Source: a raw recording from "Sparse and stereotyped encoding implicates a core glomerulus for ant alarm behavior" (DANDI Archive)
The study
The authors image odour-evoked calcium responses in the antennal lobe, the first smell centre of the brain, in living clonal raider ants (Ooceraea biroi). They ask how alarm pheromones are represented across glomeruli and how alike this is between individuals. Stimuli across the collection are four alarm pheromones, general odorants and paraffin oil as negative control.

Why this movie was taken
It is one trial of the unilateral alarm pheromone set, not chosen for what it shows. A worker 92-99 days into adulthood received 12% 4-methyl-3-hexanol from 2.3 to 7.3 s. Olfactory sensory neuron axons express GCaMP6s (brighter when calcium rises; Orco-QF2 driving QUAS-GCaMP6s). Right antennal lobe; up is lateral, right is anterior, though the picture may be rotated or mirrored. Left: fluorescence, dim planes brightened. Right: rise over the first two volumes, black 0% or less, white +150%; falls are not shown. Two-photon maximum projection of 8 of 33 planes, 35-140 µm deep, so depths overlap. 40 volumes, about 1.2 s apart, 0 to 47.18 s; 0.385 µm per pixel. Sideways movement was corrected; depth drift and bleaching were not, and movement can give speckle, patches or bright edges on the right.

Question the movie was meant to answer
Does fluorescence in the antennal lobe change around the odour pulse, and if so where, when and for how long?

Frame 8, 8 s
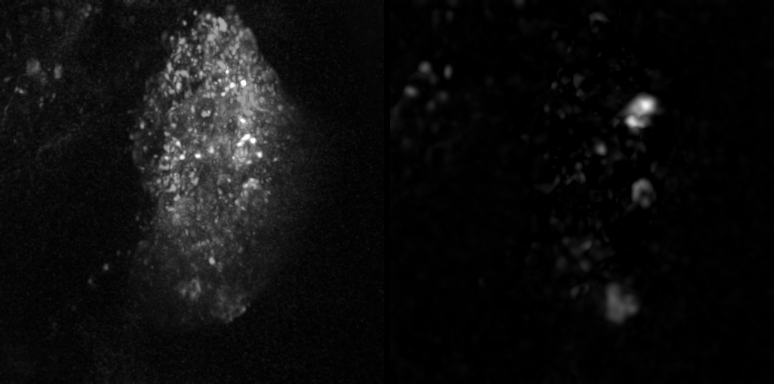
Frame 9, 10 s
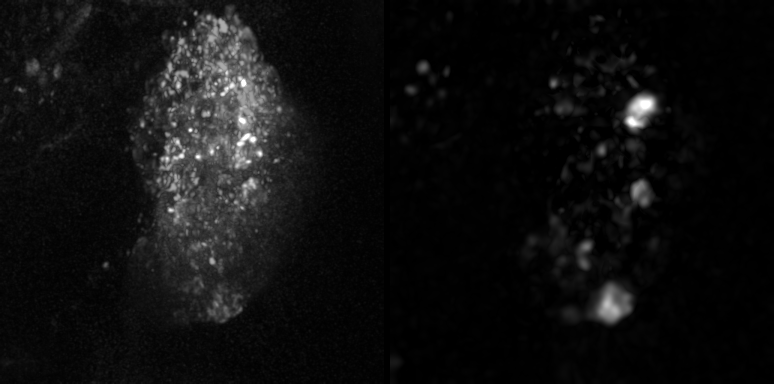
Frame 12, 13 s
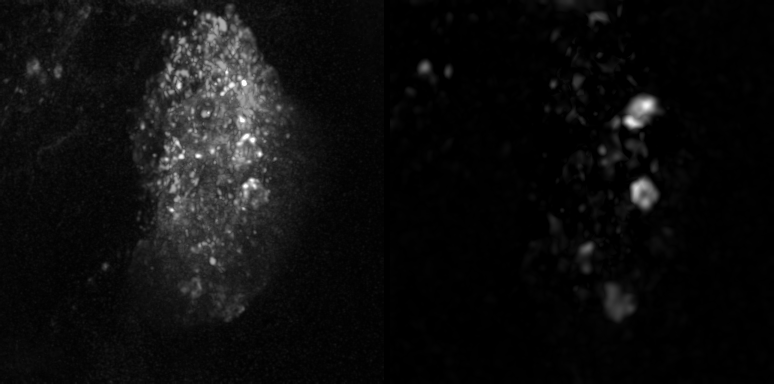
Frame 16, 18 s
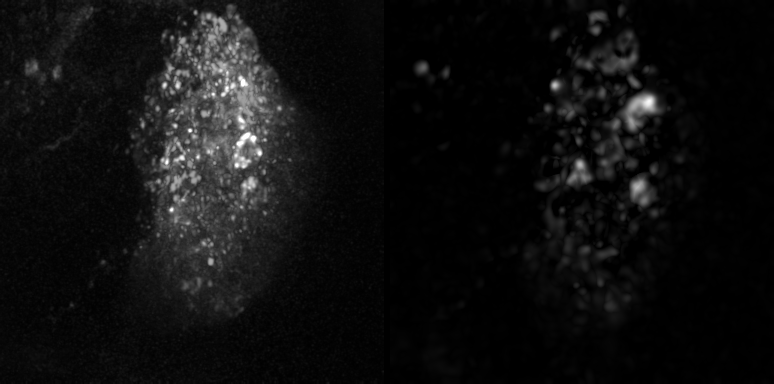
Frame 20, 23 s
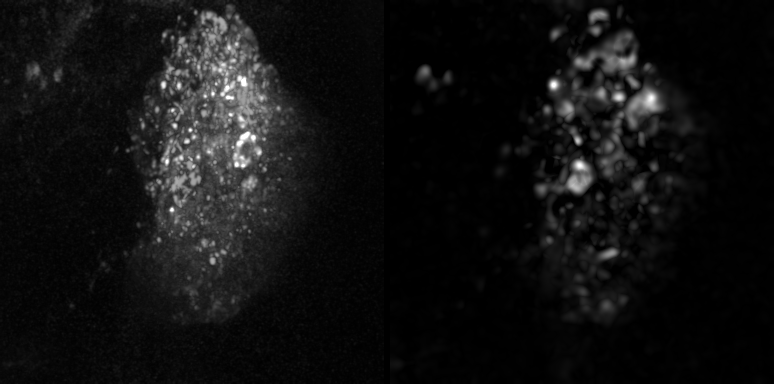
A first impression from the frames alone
Two sensory territories start together but peak and fade on different schedules. Seen: both territories are dark at 6 s, up at 7 s and stronger in place at 8 s. The lateral one peaks at about 11 s and keeps a compact core to about 30 s. The more medial one is brightest and fullest at 13 s and nearly gone by 24-25 s. Known: GCaMP6s decays over roughly a second or more, so tails of ten to twenty seconds need continued firing, lingering odour or slow calcium extrusion. Inference: odour lingering equally for both axon classes would not by itself give different falls. The axons may carry receptors with different affinity, as a high-affinity receptor keeps responding while the concentration decays. They could instead adapt differently or receive different presynaptic inhibition. Duration, and not only identity, could therefore carry alarm information. Depth shifts distort parts of both curves.

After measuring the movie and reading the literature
Two ant smell spots: later peak, unreliable fade
Two spots in an ant's smell centre light up together after an alarm odour and one peaked about one to two seconds later in three recordings from two ants, but the claim that the other stays lit longer reversed in both clear repeats, and tissue movement may explain much of it.

The tests that would settle this cannot be run here: following the same physical volume through all 33 planes, changing the dose, and measuring odour at the antenna. What follows is about curves, not their cause.

When this clonal raider ant smells 4-methyl-3-hexanol, two patches of sensory-axon terminals on the presumed anterior side of the antennal lobe become active together. Both are dark at 6 s and up at 7.3 s, in dF/F and raw fluorescence; the ring between them is not. The pair appears in 2 of 3 other hexanol movies clearly (same ant and a second ant), and not as a compact pair in 2 of 2 heptanol movies.

The medial patch peaks later: 3 of 3 movies with a secure pair, in 2 ants (13.3 v 10.9, 12.1 v 9.7, 12.1 v 10.9 s). The 13 s maximum is one volume, probably a depth jump; without it the right-panel lag here is 1.2 s, one volume. Half-way rise times are nearly equal; the delay is in the last part of the rise. Against it, halves of one patch differ almost as much on some measures, only one movie exceeds that null on both panels, and the fourth movie's uncertain match reverses by centroid time.

The longer lateral tail is visible in this movie in three of four measures, including un-normalised raw fluorescence (half fall 23.6 v 20.1 s), but vanishes after dividing by the surround (21.5 v 22.5 s). It appears in 1 of 3 secure movies; in 2 of 2 repeats the medial patch lasts longer. One repeat also drifts strongly, so this shows that the order is not repeatable rather than that the opposite is true. In this trial the tail is confined to a clipped core; its neighbour within the same patch has half fallen by 19.4 s. Meanwhile non-responding patches brighten by 50-75% and collapse at 39-40 s, and the core falls with them. Drift does not explain everything: a 12 s core decay remains in the fit.

Best explanation (inferred): a slow decay shared by both patches, distorted by depth drift and by a maximum projection that hides falls. Slow clearance of odour or calcium is plausible, untested. Receptor affinity, adaptation and presynaptic inhibition are all untested, and the affinity argument loses its premise with the repeatable tail.

The source paper was not readable. The nearest opened paper, PMC11265976, plots glomerular time series in this ant and reports one slower decline with age; PMC5696509 shows odour-by-neuron kinetics in flies. What is left is a possible one-to-two-second lag in two ants.

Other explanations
1. Receptor affinity: predicts a repeatable longer lateral tail; found in 1 of 3 secure movies. About 0.05 for the tail; untested for the lag.
2. Adaptation or presynaptic inhibition: could shape either curve; nothing here tests it. About 0.15-0.2 for the lag.
3. Shared odour lingering or slow calcium/indicator clearance: explains tails of both (half falls 18-21 s in the depth-stable movie), not the lag. About 0.8 for the common tail; untested, no odour record. Lateral and securely matched medial onset falls at frames 7-8, near nominal odour end; the posterior territory and the uncertain medial region of rec_16001967 pass threshold at frame 6.
4. Real longer firing in part of the lateral territory (core): about 0.25; cannot be excluded in this trial.
5. Medial lag from plane order within a 1.2 s volume, depth jumps, or merging of several glomeruli: about 0.6 together; lag without frame 12 equals one volume on the right panel.
6. Clipping makes lateral look early: unlikely, unclipped pixels peak at the same time and left fluorescence agrees.

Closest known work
PMC11265976 (opened) is nearest: same ant line, GCaMP6s in OSNs, per-glomerulus time series, and one kinetic remark, 3-hexanone in PG_b peaking lower but declining more slowly in old ants. Differs: age effect, other odour, not two glomeruli within one trial.
PMC5696509 (passages opened): Drosophila OSNs have fast and slow calcium responses set by the odorant-OSN pair and not by measured stimulus dynamics alone. The principle is the same; species and odours differ.
PMC5960692 (passages opened): on, off and prolonged glomerular ORN-axon responses in Drosophila, not predictive of odour identity after the pulse.
PMC11449909 (not opened, a check listing): stimulus-duration coding in moth pheromone neurons.
Left as new: only a possible 1-2 s lag between two territories for this odour in this ant, in 2 ants.

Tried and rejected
Projection check: the right panel takes the largest dF/F over 8 planes 15 um apart, hides falls and clips; it could produce both a false tail and a shifted peak. Depth registration is impossible from it. The two-volume baseline was itself at a slightly different depth (texture correlation of frame 1 with frames 9-11 0.74).
Against the lag: centroid time is reversed in rec_16001967 (CI -0.78 to -0.20 s) and marginal in rec_15998304 (0.00 to 0.39); early/plateau difference CIs include zero there (both up to +0.01). Splitting one territory in half as a null gives no peak difference in main or rec_15998304, but up to 8.5 s in the medial territory of rec_15996093, so its peak time is unreliable. Null early/plateau differences reach 0.30, 0.24, 0.20 against observed right-panel 0.45, 0.60, 0.15 and raw-left 0.24, 0.46, 0.29: only rec_15996093 exceeds its null on both panels. Pixel bootstraps treat pixels, not ants, as samples.
Sideways motion under 0.5 px: rejected as cause. Bleaching: ring and control region fall over the movie, so cannot make a one-sided tail alone. Heptanol movies are not blank controls and regions there were placed by eye.

